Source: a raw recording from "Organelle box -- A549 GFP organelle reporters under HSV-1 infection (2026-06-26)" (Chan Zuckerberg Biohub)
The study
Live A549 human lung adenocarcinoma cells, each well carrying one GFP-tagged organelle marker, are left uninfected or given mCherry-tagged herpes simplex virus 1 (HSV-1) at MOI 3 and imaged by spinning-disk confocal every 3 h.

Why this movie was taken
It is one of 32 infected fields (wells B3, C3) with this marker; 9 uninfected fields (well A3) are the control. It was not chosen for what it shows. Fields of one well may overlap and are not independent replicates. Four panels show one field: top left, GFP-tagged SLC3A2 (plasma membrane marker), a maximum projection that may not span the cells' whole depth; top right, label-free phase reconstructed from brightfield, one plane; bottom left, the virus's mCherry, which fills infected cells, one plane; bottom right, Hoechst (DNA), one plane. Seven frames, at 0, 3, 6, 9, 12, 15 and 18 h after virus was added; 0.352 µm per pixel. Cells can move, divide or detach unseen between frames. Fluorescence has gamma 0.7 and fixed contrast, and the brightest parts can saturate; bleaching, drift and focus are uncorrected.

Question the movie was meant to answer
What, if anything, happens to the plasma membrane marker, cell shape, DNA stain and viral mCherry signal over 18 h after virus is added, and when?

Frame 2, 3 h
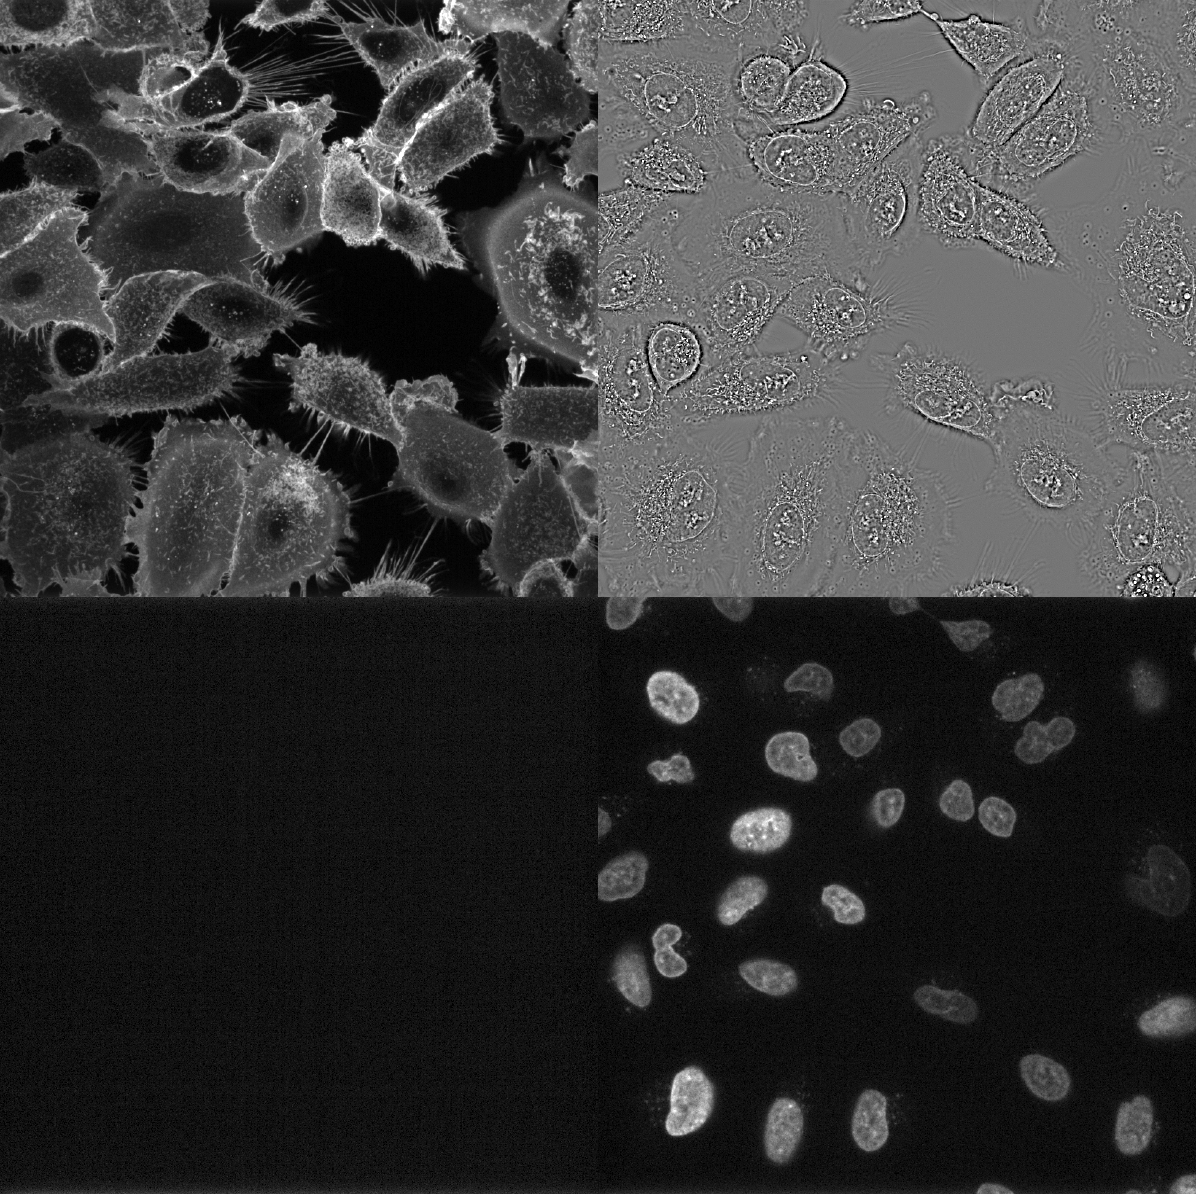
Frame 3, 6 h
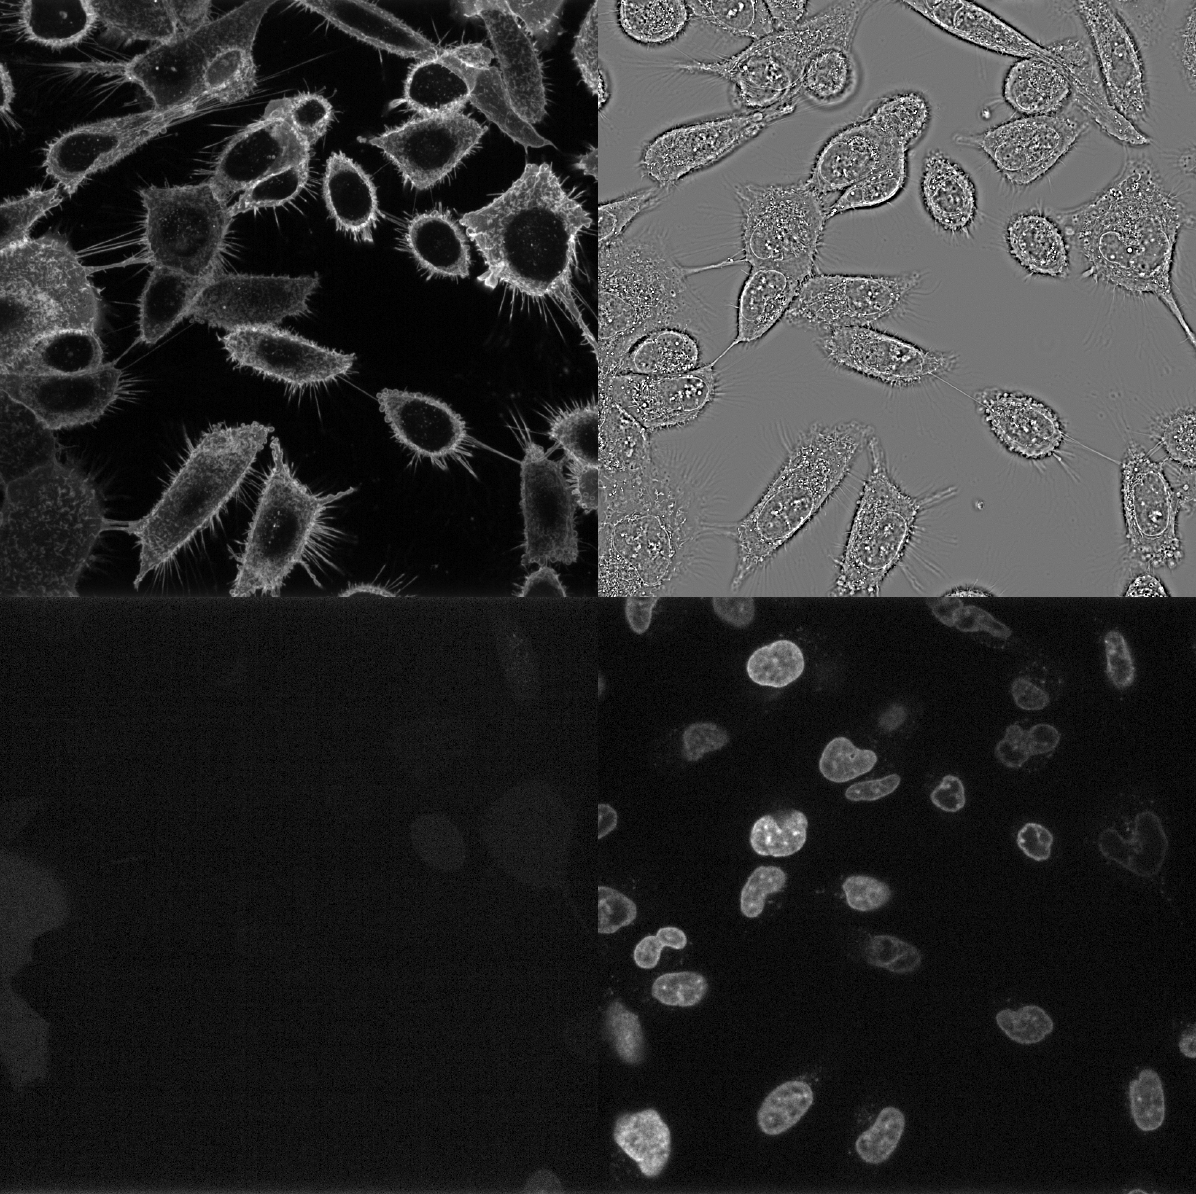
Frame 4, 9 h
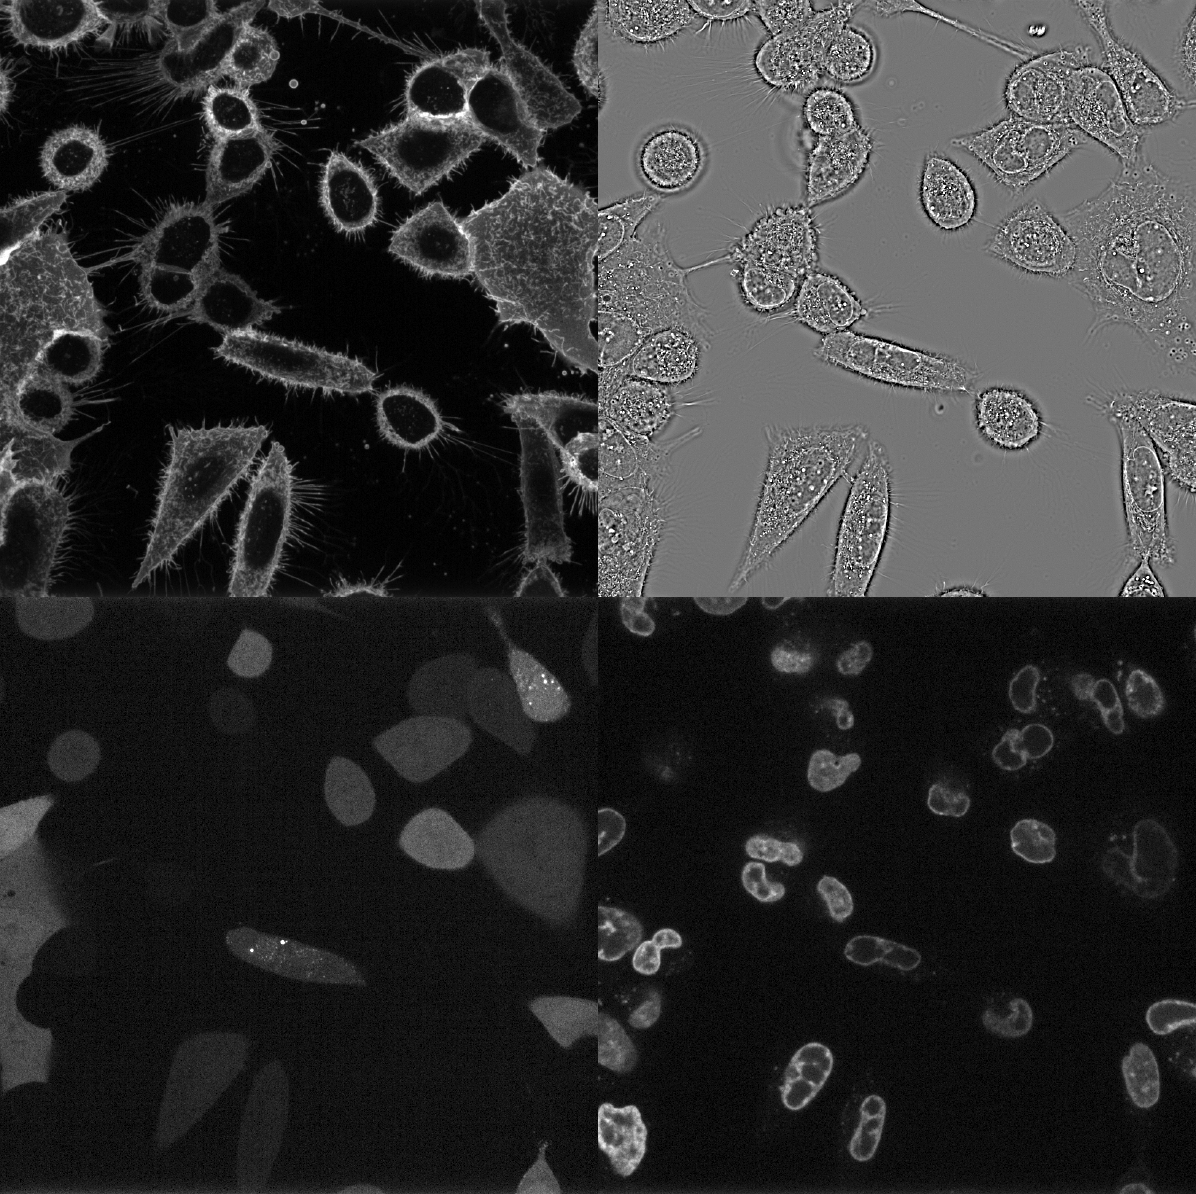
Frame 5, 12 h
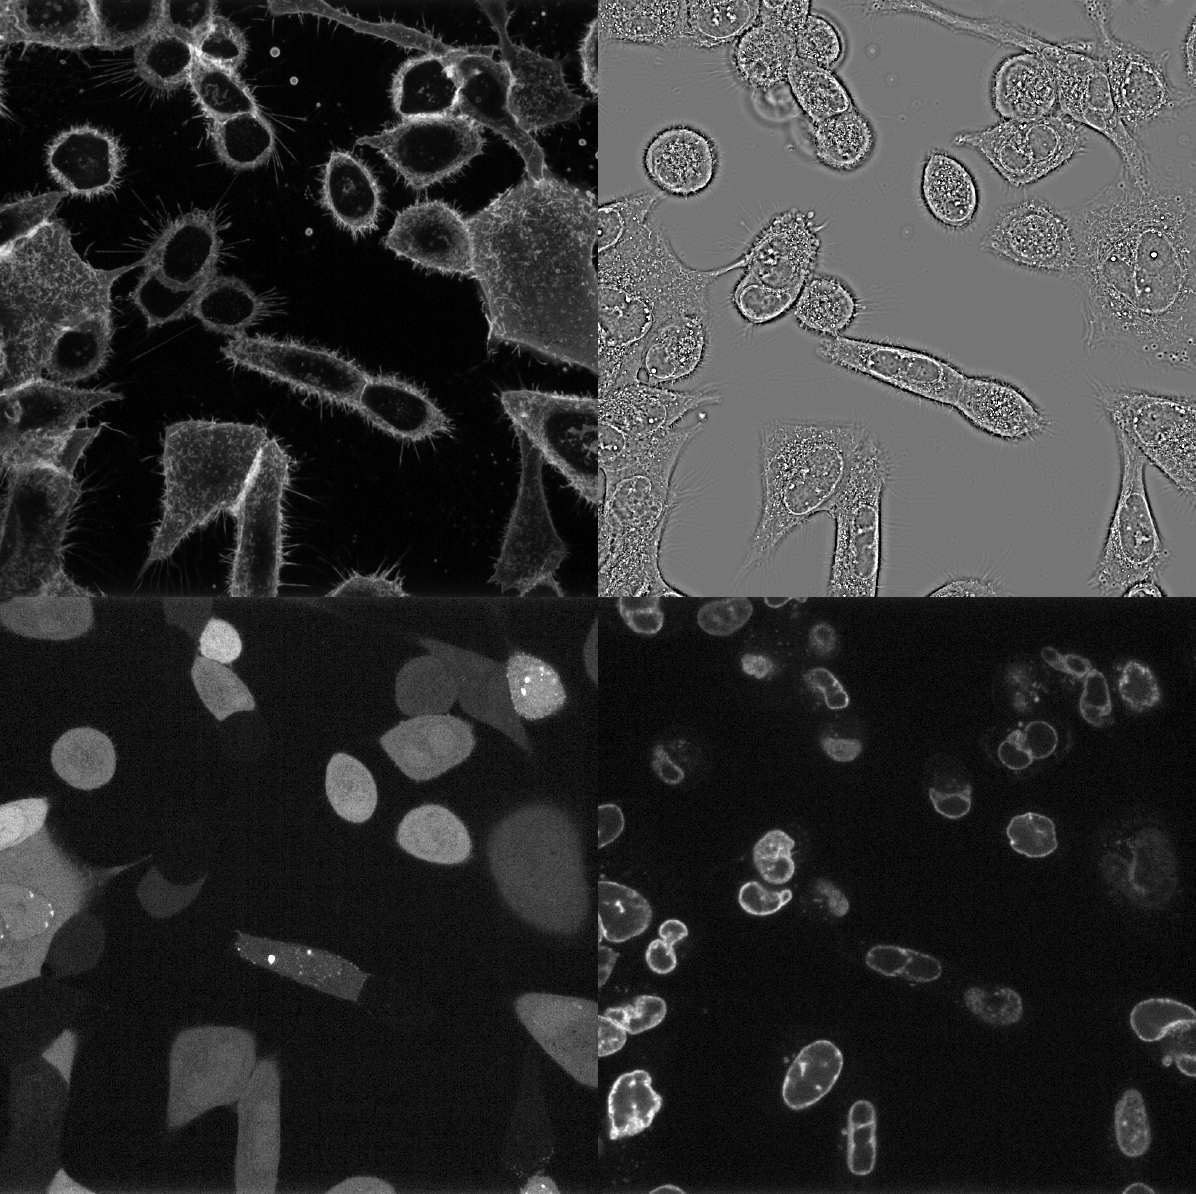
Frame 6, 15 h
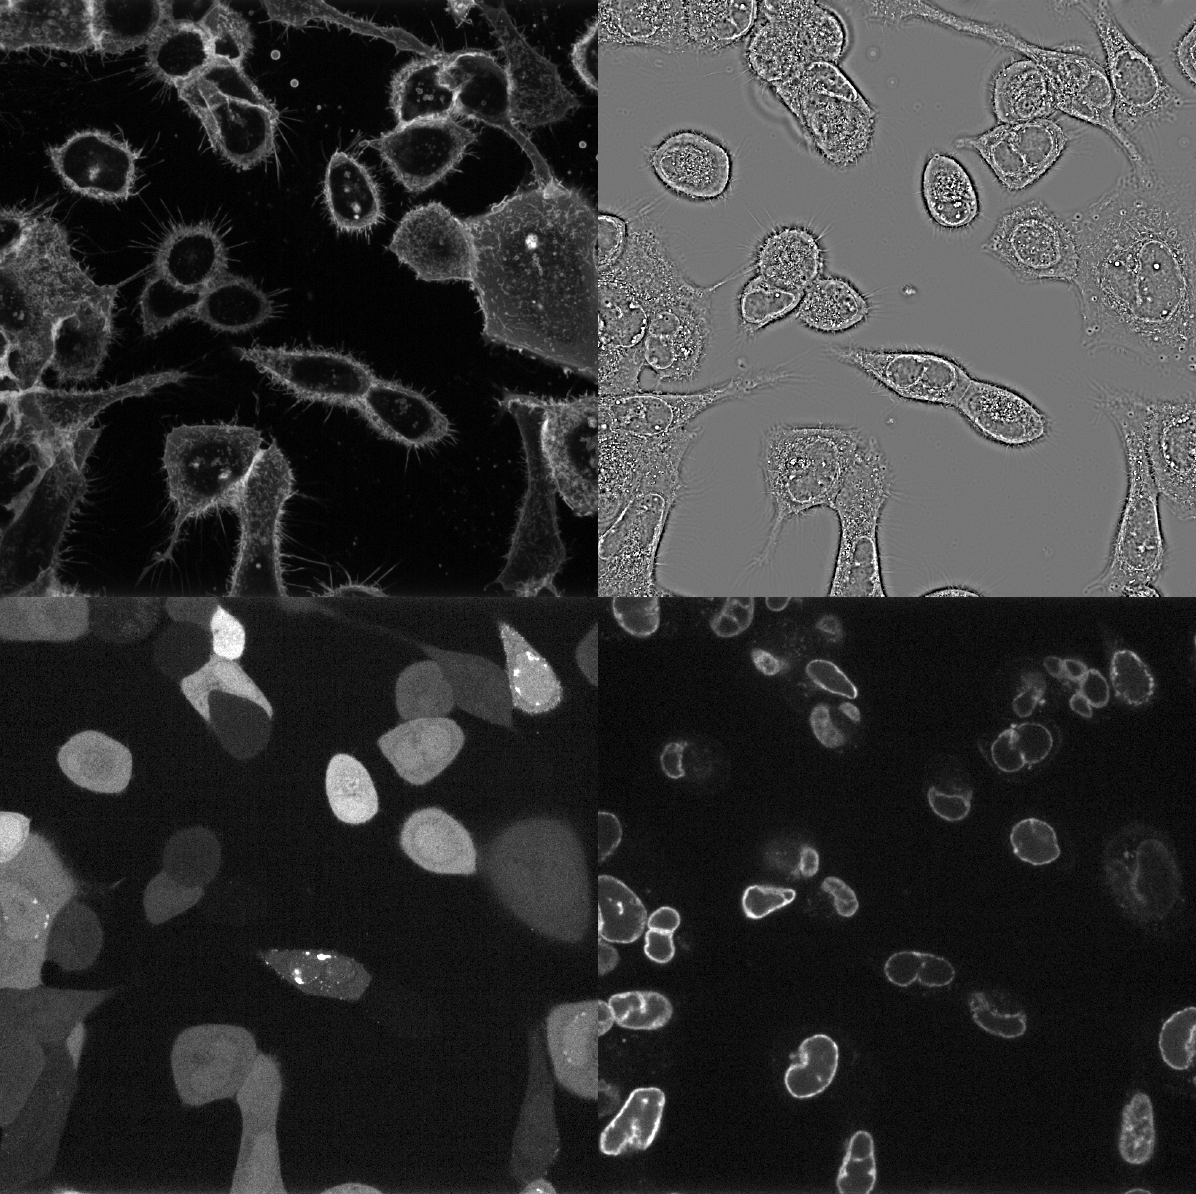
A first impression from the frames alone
The earliest mCherry-positive cells are among those that stay broad or re-spread. Seen: at 6 h the few mCherry-positive cells include broad left-edge cells, the large right cell and its small neighbour. The left-edge cells stay broad, and the other two re-spread by 9 h. Many cells without detectable reporter at 6 h are narrow or rounded, and several stay so. Inference: retraction may be an early response to virus entry or inoculum that viral gene expression later relieves, rather than a cytopathic effect that grows with expression. Alternatively, large adherent cells may both take up more virus and resist rounding. The sample is small, and the slender lower cells are partial exceptions.

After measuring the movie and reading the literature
First virus-lit cells are usually not broad
In this movie of herpes-infected lung cells a few of the first cells to light up with the virus's red reporter are broad or spread out again, but across four fields the first cells to light up are usually the smaller ones and regain area no more convincingly than others once size is considered.

The tests that would decide the mechanism cannot be run: there is no UV-inactivated virus, no block to viral gene expression, and frames are 3 h apart. Of those I could run, most went against the observation as a rule.

Infected fields lose membrane-covered area by 6 h in 4 of 4 movies, while 0 of 2 uninfected movies do. The record mentions no mock inoculum.

The named cells are real. In the main movie 4 tracked cells have reporter at 6 h. The giant right-hand cell, already huge at 0 h, contracts to about 1070 um2 and then covers at least 2070 um2 at 9 h, with its mCherry outline growing too; its neighbour's outline grows 1.4-fold; the left-edge cell stays broad; the fourth is a small edge cell.

The title does not generalise. Of 20 hand-paired positives in four fields, 3 are broad at 6 h. Positives are smaller (399 vs 542 um2), and 2 of 15 gain 1.25-fold by 9 h against 4 of 40 negatives. With size and field controlled, reporter no longer significantly predicts area change (0.19, p=0.18); it does if cells cut by the frame are included (0.34, p=0.006).

A weaker pattern remains. Cells still dark at 9 h shrink to 0.65-fold by 12 h and 0 of 10 grow, against 1.08 and 1.02 in cells lit by 6 or 9 h (adjusted p=0.009). The main movie drives much of this: without it the adjusted p is 0.12 to 0.18, and from 6 to 9 h there is no effect. Masks rebuilt without mCherry gave the same picture, so mask construction is not the cause.

My best reading is an early contraction shared by infected cells, reporter onset at varied times, and later area change governed mostly by remaining size. I had favoured 'early cells contract sooner', but early-reporter cells were already smaller at 3 h and did not contract more from 0 to 6 h (poor tracks). They may simply be small cells, or thick ones that a single plane detects first. That viral expression relieves retraction is neither shown nor excluded.

The nearest opened paper, PMC10374626, found a high-expressing subpopulation smaller and rounder but no correlation of cell size with expression. Onset is known to vary by hours (PMC5671993). What is left as new is only area change tracked around reporter onset, and it is weak. Claims cover the hand-paired cells of four fields in two wells; tests are exploratory and cells are not independent.

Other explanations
1. Early-reporter cells are simply smaller from the start, and regression to the mean does the rest. For: 0 h, 3 h and 6 h size correlations; size adjustment removes most of the effect. Against: late-reporter shrinkage survives adjustment pooled (p=0.009), though not without the main movie (p=0.12 to 0.18). About 25%.
2. Viral gene expression relieves an entry-triggered retraction (first reader). For: two re-spreading main-movie cells, edge-inclusive correlations, late-reporter cells keep shrinking. Against: frank re-spreading 2/15 vs 4/40; positive-at-6 does not differ from first-at-9. Its tests (UV-inactivated virus, block of gene expression, finer sampling) cannot be run here. About 10%.
3. Large adherent cells take up more virus and resist rounding. For: 3 of 20 positives. Against: negative size correlation in hand-paired cells. About 5% as a rule; possible for those 3 cells.
4. Detection artefact: one confocal plane and nuclear means may favour thick, rounded cells, making small cells seem early. Not excluded for the size association. About 10%.

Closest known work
Nearest: PMC10374626 (opened in passages). Same: single-cell HSV-1 expression against cell size and shape, including A549; a high-expressing subpopulation is smaller and rounder, which agrees with my direction; but cell size showed no correlation with viral gene expression, which does not. Differs: fixed cells, so no area change in time. Left as new: only the tracked area change around reporter onset, and that is weak here.
PMC5676043 (opened in passages): time-lapse HSV-1; cell cycle, motility and local density predict viral expression. Differs: no re-spreading after onset in the passages read.
PMC5671993 (opened in passages): onset varies by more than 3 h between cells. Supports asynchrony; no shape.
PMC10317221 (opened in passages): rounding as classic cytopathic effect, lost in a VP22-deleted virus that still replicates. Fibroblasts; no re-spreading.
PMC6070287 (opened in passages): early translation shut-off then recovery in single cells, which look morphologically normal. An analogy only.
Searches found no report of re-spreading timed to reporter onset; titles and abstracts only.

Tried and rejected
Automatic tracking mis-segmented key cells; used only for the weak 0 h and 3 h comparisons. Hand-paired nuclei replaced it. Those masks added bright mCherry pixels to the foreground, which could have inflated areas of positive cells only; rebuilt from GFP alone, with fixed and brightness-scaled thresholds, and the results barely moved. One leaking mask (small neighbour) was replaced by an estimate of 330 um2 (mCherry 302 plus rim); checks use the uncorrected value, 39 and 40 the corrected one. Connected-component GFP thresholds merge neighbours and were discarded. Ambiguous or merged nuclei were left out, favouring isolated, slow cells. My earlier reading that early cells shrink first and then stabilise was withdrawn because 0-6 h contraction does not track reporter level. GFP is a maximum projection: overlap can merge cells, and it may miss height. mCherry is one plane. Neither, nor saturation (none at 6 h), produces the giant cell's re-spreading, seen in both channels; but the plane could produce the size-onset link. No averaging was applied; 4 of 32 infected fields were examined.

